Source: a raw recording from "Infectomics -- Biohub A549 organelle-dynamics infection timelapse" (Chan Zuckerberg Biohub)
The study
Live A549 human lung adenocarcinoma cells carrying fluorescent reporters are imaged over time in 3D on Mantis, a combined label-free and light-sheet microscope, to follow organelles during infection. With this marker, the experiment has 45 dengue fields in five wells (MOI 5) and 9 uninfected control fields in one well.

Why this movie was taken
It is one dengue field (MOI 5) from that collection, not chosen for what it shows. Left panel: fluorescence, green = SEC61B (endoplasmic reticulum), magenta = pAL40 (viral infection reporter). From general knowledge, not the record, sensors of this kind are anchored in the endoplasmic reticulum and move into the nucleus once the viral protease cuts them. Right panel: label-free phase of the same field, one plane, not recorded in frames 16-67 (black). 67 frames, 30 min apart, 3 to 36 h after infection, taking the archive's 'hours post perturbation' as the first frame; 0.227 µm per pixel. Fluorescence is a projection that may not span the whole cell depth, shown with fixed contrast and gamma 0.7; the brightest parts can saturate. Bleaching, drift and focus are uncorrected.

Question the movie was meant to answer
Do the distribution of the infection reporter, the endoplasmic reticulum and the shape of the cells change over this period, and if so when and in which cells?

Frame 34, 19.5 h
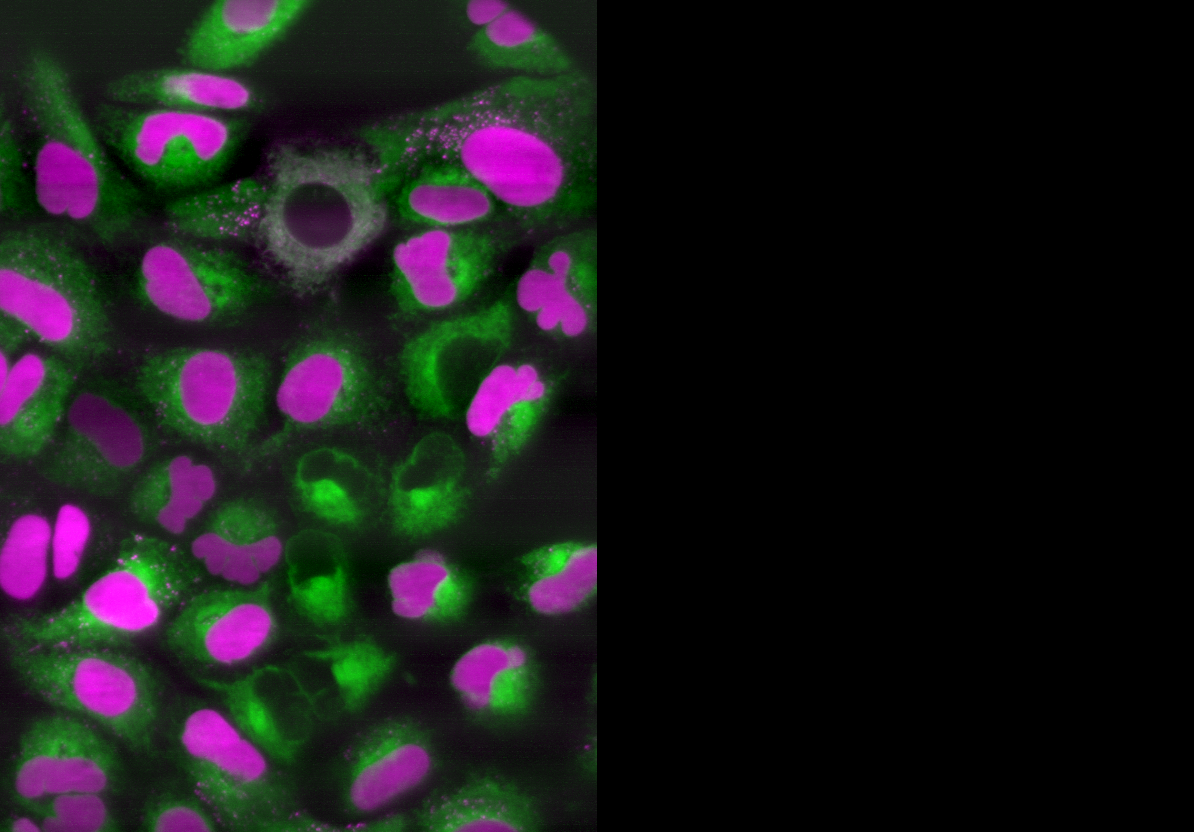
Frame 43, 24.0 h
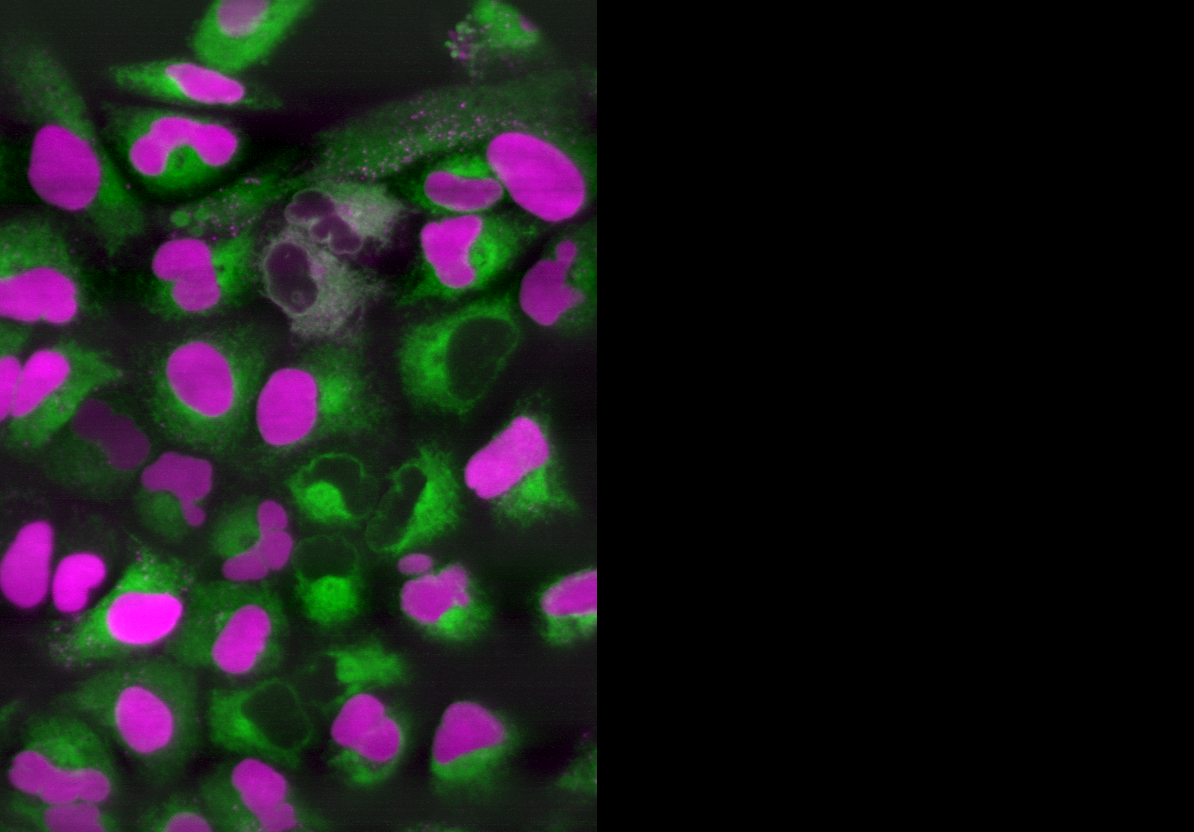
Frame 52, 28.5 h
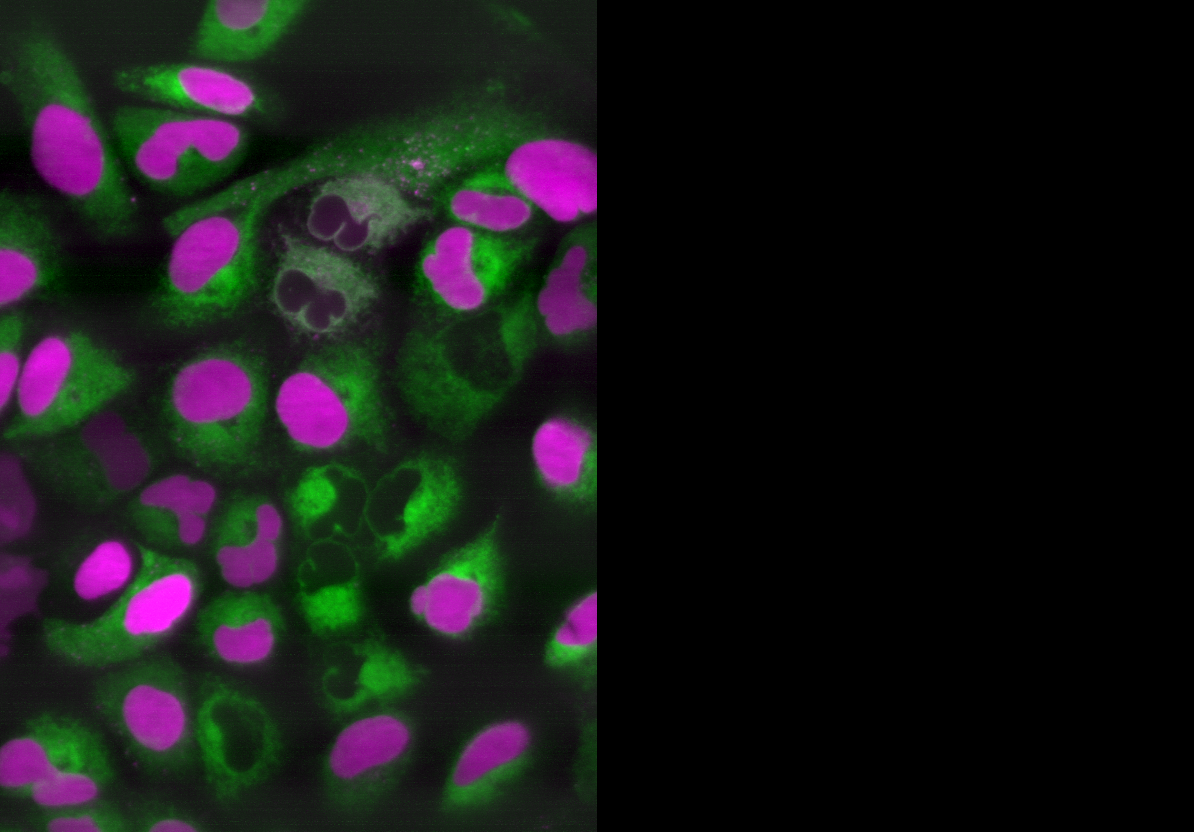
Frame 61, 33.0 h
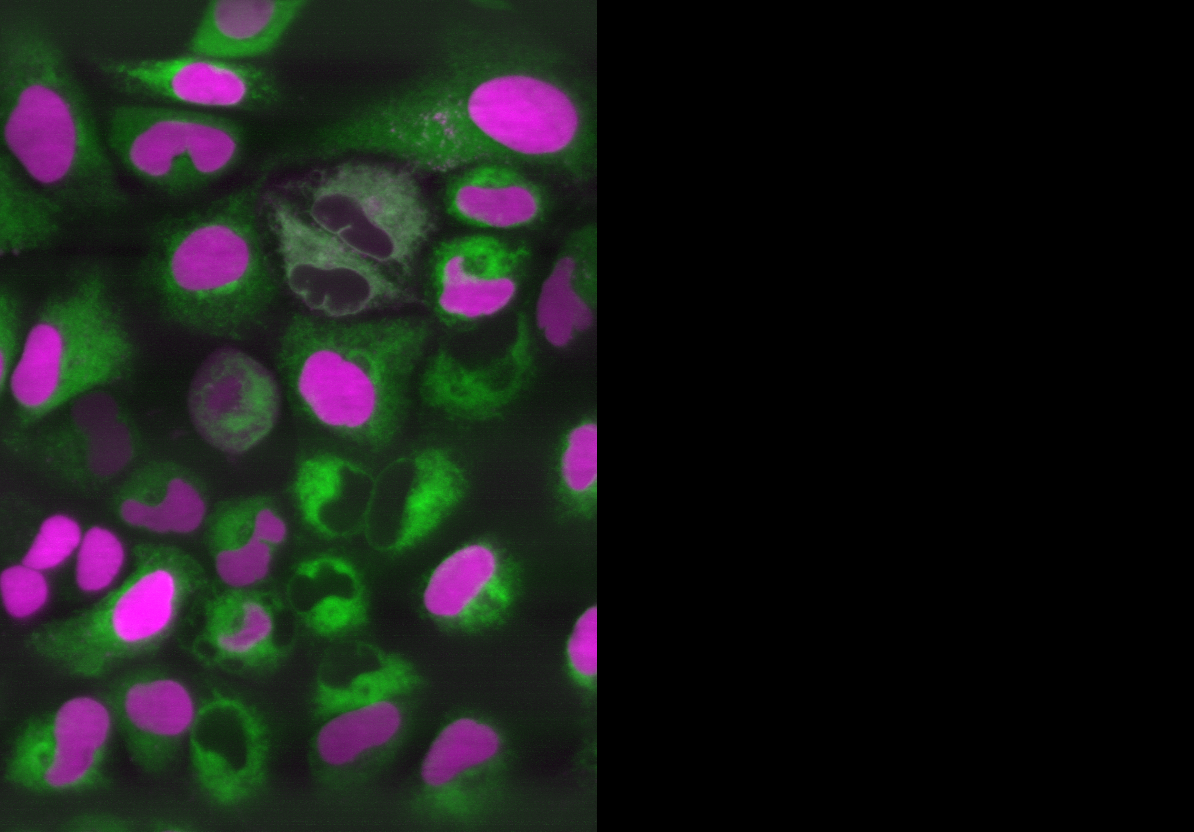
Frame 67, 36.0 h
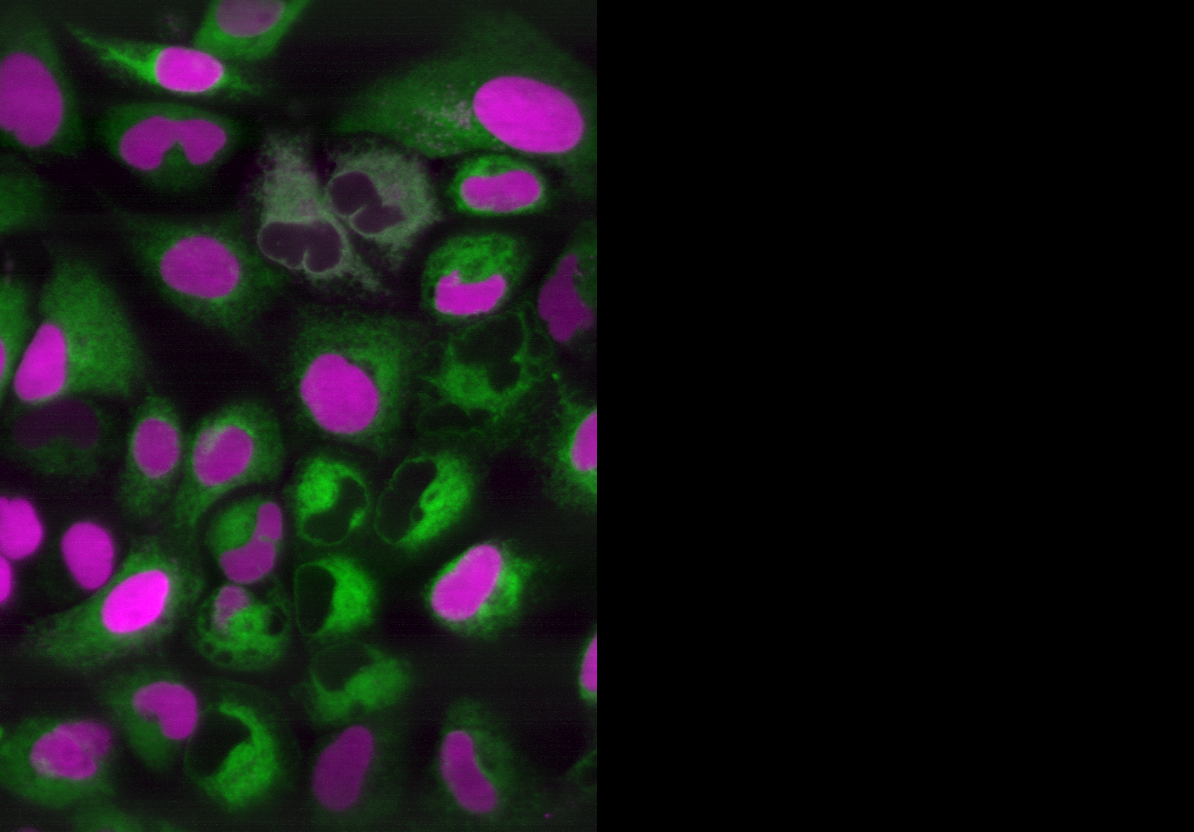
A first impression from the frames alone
A lineage that keeps pAL40 tethered through mitosis and to 36 h. Seen: this cell keeps a dark nucleus while almost all pAL40-expressing neighbours load theirs. It rounds at 20.5 h with pAL40 following the ER layers around a chromosome-excluded zone. Both daughters keep cytoplasmic pAL40 to the end. The adjacent cell, similar in size and expression at 3 h, fills from about 11 h and divides by 14 h. Known: mitosis opens the envelope, so a soluble importable fragment should re-enter daughter nuclei. Inference: the reporter is uncleaved, so the lineage either escaped infection at MOI 5, blocks replication or carries a defective reporter. If the two neighbours are sisters, which is not known, they diverged strongly.

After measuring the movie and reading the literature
One cell family that never switches on
In a dengue-exposed culture where nearly every reporter-carrying cell turns its nucleus magenta, one cell and its two daughters keep the reporter outside the nucleus to 36 hours, as uninfected cells do; whether they escaped infection was not tested.

The decisive test, staining for NS3 or dsRNA, could not be run, so why this lineage stays dark is untested. What is seen is one founder, one division and two of two dark daughters, in one of five dengue movies.

The pAL40 reporter is expected to sit on the ER until viral protease frees it to enter the nucleus (general knowledge in the record; published for FlavER). Most reporter-carrying cells here do that: control-like cytoplasm falls from 0.64 of cell area at 3 h to 0.09 at 19.5 h. One cell keeps a nuclear-to-cytoplasmic ratio of 0.19-0.56 from 3 to 20 h, while the adjacent cell goes from 0.29 to 1.56 between 8.5 and 12.5 h. It rounds at 20.5 h with reporter layered around a dark chromosome zone, and its daughters' nuclei close dark. Their ratios are 0.23-0.64 at four times to 36 h; six control cells gave 0.21-0.70.

A responder dividing in the same field at about 32.5-33.5 h spills reporter into the cytoplasm and refills both daughter nuclei by 34 h. A second, in B2, does likewise. One control division followed stays tethered. So the lineage held little or no free reporter.

Chance escape is the simplest cause. Nominal MOI 5 predicts 0.7% undosed cells, though effective MOI and founder number are unknown. The parent's ER is as even as in controls, but the comparison is not time-matched, and one daughter's ER resembles responders. A transient rise of the parent's nuclear signal, 30 to 106, also runs against a perfectly inert reporter, though it stays in the control range. Failure of secondary spread to reach the pair favours a block; a defective reporter is made less likely by a responding neighbour that is probably the sister, whose birth was not filmed.

Projection: depth projection would add overlying cytoplasm to a nucleus and so could explain the faint nuclear signal. It cannot readily hide a filled nucleus, because neighbours in the same frames show theirs, and nuclear envelopes are sharp at frames 38-67. A partial-depth projection could miss other dark cells, so rarity is a lower-confidence statement.

No clear repeat appears in the four other dengue movies; A4 has one unresolved edge cell. The nearest paper opened, FlavER, defines both reporter states; following a non-responder through mitosis is all that is left as new, in partial reading. Viral staining and sister concordance over all 45 fields would decide whether inheritance matters.

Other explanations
1. Infected or exposed but blocked before enough protease was made (about 17%). For: surrounded by loaded cells, no secondary capture by 36 h; one daughter's uneven ER. Against: no reporter release. Not separable from escape without viral staining.
2. Reporter that cannot be cut or imported (about 9%). For: reporter expression is heterogeneous, with several reporter-negative cells in the field; one daughter's uneven ER. Against: the probable sister with matched expression responds normally, though sisterhood is inferred; an import-only defect should give diffuse signal, but it stays on ER and nuclear envelope.
3. Slow cleavage below detection (about 3%). For: transient nuclear rise 30 to 106. Against: falls before division; no upward trend in daughters.
4. Artefact (about 1%). Cells in the same frames load; bleaching would dim both compartments; the patch is coherent across frames. Projection is treated in the report.

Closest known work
Nearest, opened in passages: PMC9640912 (FlavER). Same: ER-anchored NLS reporter released by DENV NS2B3, time-lapse, nuclear signal from about 8 h, ER-retained when uninfected or protease-dead. Differs: U2OS/Huh7, 20 h imaging at MOI 10; the passages I read contain no persistent non-responder and no reporter followed through mitosis. What is left as new is only that single-lineage description, with a responder mitosis as comparison.
PMC5697845 (DENPADS, opened in passages). Same: NS3-dependent release from the ER, positive fraction depends on dose. Differs: flow cytometry readout, no lineages.
Search results only, not opened: PMC7600424 (enterovirus release reporter), PMC6798124 (influenza heterogeneity and MOI), PMC11915858 (DENV single-cell transcriptomes). Searches on sister inheritance and division during infection gave no direct match.

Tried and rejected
Automatic tracking of the lower daughter, a loaded cell and a reporter-negative nucleus merged with surroundings; hand-placed discs used instead, where the frame-67 left-responder cytoplasm disc was misplaced and is ignored. Automatic nuclear counting gives 17-24 objects per dengue field but 16 false objects in the control, so no reliable cell fraction is claimed. SEC61B evenness does not classify the daughters. Lobed nuclei were not taken as an infection sign because they also occur in the control. Retained patches in B2: the frame-45 one is a mitotic responder that reloads; the frame-56 one was not inspected, but is gone by 67. In the control division, one daughter nucleus looks brighter than the other, so tethered cells vary in nuclear background. Two extra folders in the sandbox, beyond the five movies opened, were not used. No tool calls remained for a time-matched ER comparison or a founder count.

